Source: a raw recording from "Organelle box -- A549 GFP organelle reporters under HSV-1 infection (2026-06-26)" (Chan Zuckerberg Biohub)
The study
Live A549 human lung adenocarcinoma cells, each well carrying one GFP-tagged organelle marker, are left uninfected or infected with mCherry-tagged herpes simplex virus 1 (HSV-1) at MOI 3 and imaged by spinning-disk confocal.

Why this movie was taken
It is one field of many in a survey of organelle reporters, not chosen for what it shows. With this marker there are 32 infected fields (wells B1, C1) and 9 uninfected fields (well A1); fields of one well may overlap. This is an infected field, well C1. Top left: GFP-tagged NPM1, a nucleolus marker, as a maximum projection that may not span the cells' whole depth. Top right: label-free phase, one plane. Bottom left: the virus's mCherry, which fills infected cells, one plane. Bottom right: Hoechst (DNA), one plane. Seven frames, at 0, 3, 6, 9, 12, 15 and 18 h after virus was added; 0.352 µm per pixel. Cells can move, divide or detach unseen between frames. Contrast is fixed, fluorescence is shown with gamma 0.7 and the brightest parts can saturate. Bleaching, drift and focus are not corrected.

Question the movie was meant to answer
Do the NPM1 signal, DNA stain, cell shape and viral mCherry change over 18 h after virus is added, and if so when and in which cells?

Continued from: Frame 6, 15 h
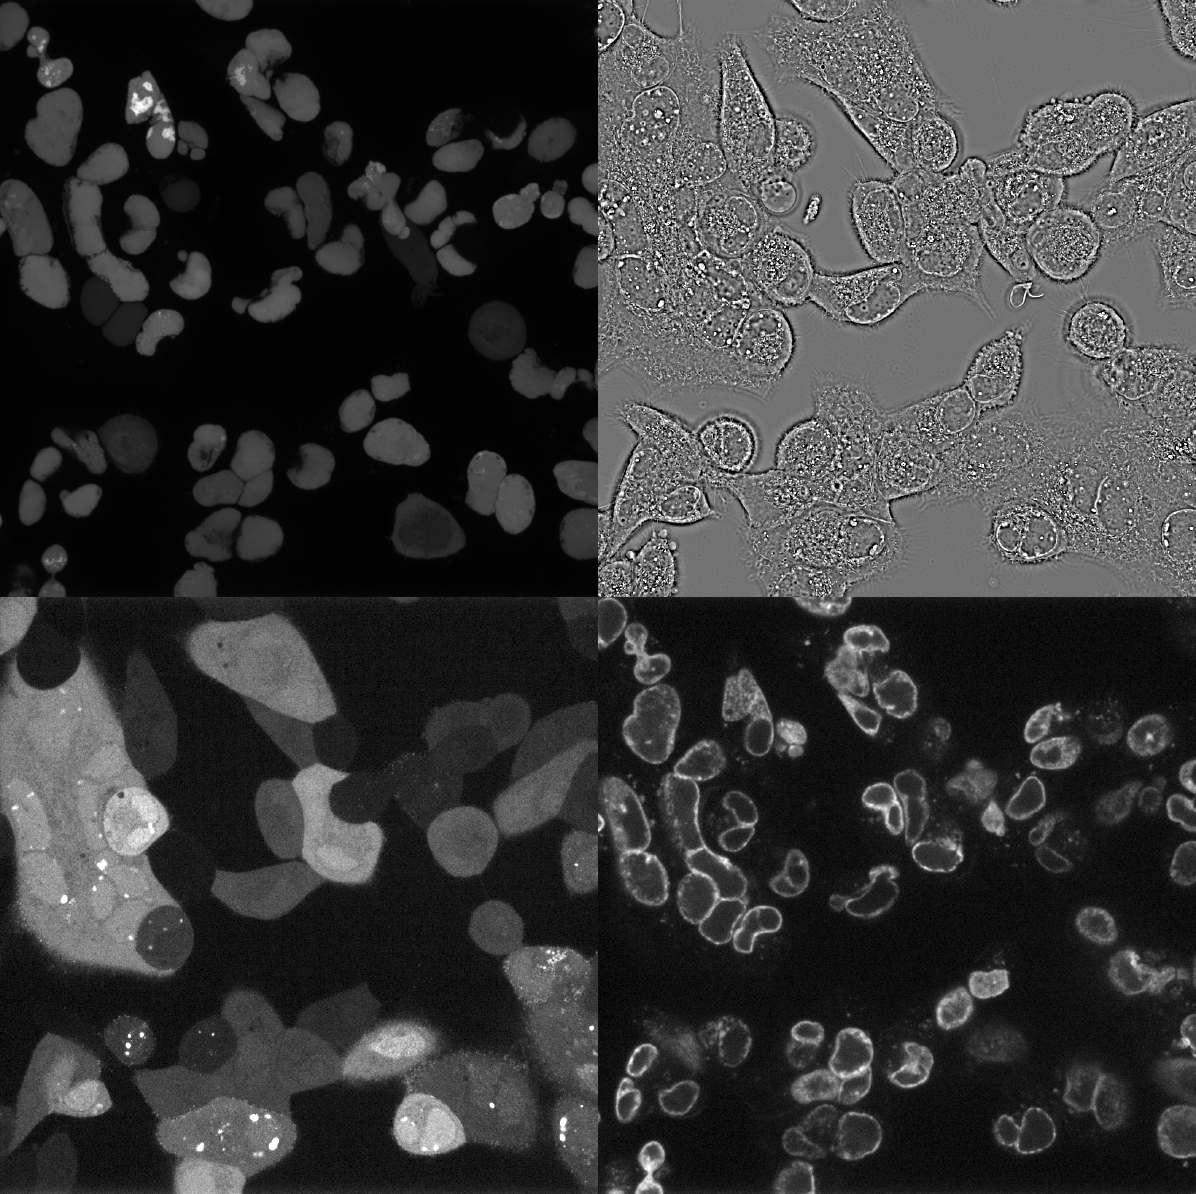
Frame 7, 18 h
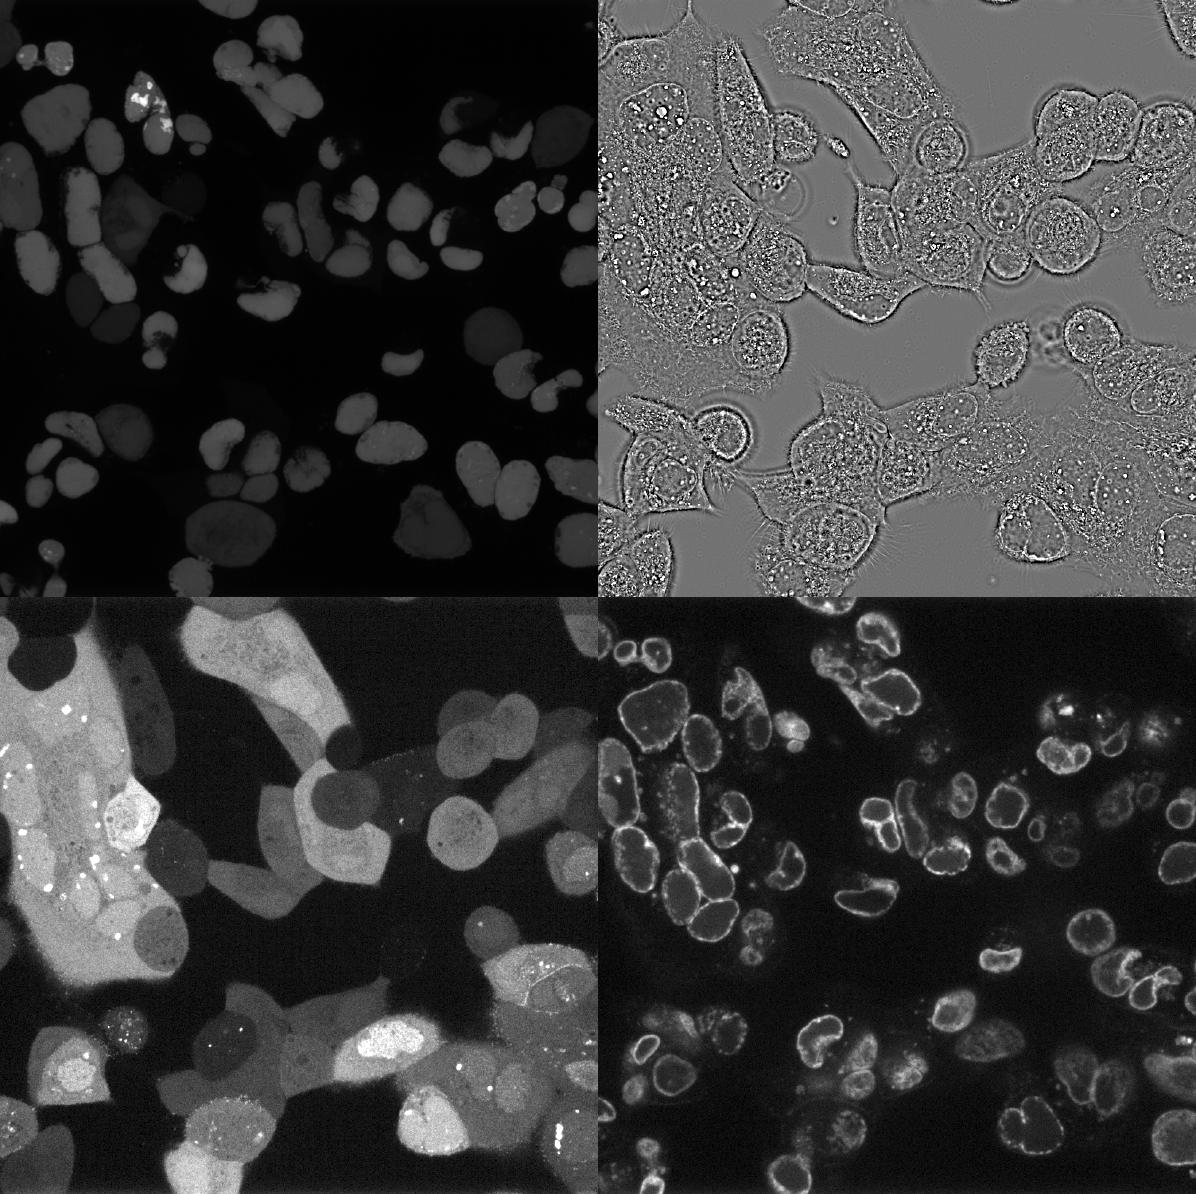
Late infection is now costing more cells their nuclear compartment. In the sharply mCherry-bright cell at the syncytium's edge, NPM1 was confined to a kidney-shaped nucleus at 15 h and now spreads dimly through the whole cell, while Hoechst still marks a nucleus. The oval cell with many mCherry puncta has changed similarly: two NPM1-filled nuclei have given way to even, cell-wide NPM1, and its DNA rims have become faint and speckled. NPM1 dims as it spreads, consistent with dilution through a leaky envelope, though failed import or degradation could contribute. Leakage occurs in both bright and weak mCherry cells, so reporter level alone does not predict it.

The syncytium's mCherry rises further, concentrating in nuclei and bright puncta, probably accumulated viral protein, so expression apparently continues after fusion. More cells round up, but many stay attached. The spindle-shaped cell keeps smaller, still-bright nucleoli and weak mCherry, so infection remains unsynchronised at 18 h.

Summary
HSV-1 takes over the nucleus, where it transcribes and replicates its DNA, at the expense of nucleolar ribosome assembly. At 0–3 h the A549 cells form a spread sheet with no detectable viral mCherry, but nucleolar NPM1 already falls by 3 h, which uninfected fields do not show. By 6 h a few cells express mCherry, some nuclei have chromatin rims around dark interiors, probably because replication compartments push host DNA outward, and nucleoli shrink in the first positive cells. At 9 h mCherry surrounds nearly half the nuclei, several with rimmed DNA and even NPM1; gaps widen, and one multinucleate area has probably fused. Between 9 and 12 h further nuclei lose their nucleoli as chromatin hollows and mCherry appears, and the syncytium probably takes in another cell. At 15–18 h NPM1 spreads cell-wide in some infected cells, suggesting a leaky envelope or failed import, more cells round up, and mCherry is higher still. Infection stays unsynchronised: one weakly positive cell keeps bright nucleoli.

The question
All four readouts change. mCherry surrounds about 11% of nuclei at 6 h, 45% at 9 h, 84% at 12 h and nearly all by 15–18 h. Chromatin rims appear from 6 h and are widespread by 12 h; cell retraction starts by 6 h, with rounding and probable fusion following. The nucleolar share of NPM1 falls from about 24% at 0 h to 15% at 3 h, 11% at 6 h, 6% at 9 h and 2% at 18 h, and single nuclei can be followed losing it from 3 h on. NPM1 per nucleus also falls by more than half, so loss or reduced synthesis accompanies redistribution. Two uninfected fields keep their nucleoli, chromatin texture and spread cells for 18 h and show no mCherry, so bleaching and focus do not explain the changes; they are sparser and come from one well. The changes broadly accompany mCherry, but NPM1 starts to fall before detectable reporter, and one positive cell keeps its nucleoli. Even NPM1 and abnormal nuclei already existed at 0 h. Three-hour gaps, cell movement and single planes limit timing.

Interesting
1. Nucleolar NPM1 falls by 3 h, before any reporter is detectable, in three infected fields from two wells but not in two uninfected fields. Early viral proteins, host shutoff or the inoculation itself could cause it. Confident of the fall, unsure of its cause. Test: image every 20 minutes with an ICP4 reporter, add mock and UV-inactivated inoculum at matched density, and block replication with acyclovir. The hollow nuclei at 6 h, by contrast, mostly lie in faintly mCherry-positive cells.

2. NPM1 spreads through whole cells at 15–18 h in both bright and weak mCherry cells. Nuclear rupture, failed import or dispersal of NPM1 from a dying cell could explain this. Confident of the spread, unsure of its cause. Test: co-express an import-dependent fluorescent cargo and lamin or BAF reporters, with a death dye.

3. The probable syncytium has even mCherry from 9 h, takes in a reporter-negative neighbour by 12–15 h, and lines up hollow nuclei in an arc, yet their NPM1 levels stay several-fold apart. Fusion may carry infection into new nuclei, while NPM1 exchanges poorly between them. Wild-type HSV-1 KOS made non-syncytial plaques in Vero cells, whereas some UL24 mutants made syncytia (PMC10535440), so virus strain and cell type matter. Fairly sure of fusion, guessing about the rest. Test: mix cells with two cytoplasmic dyes, mark membranes, block gB-mediated fusion, and photobleach NPM1 in one nucleus.

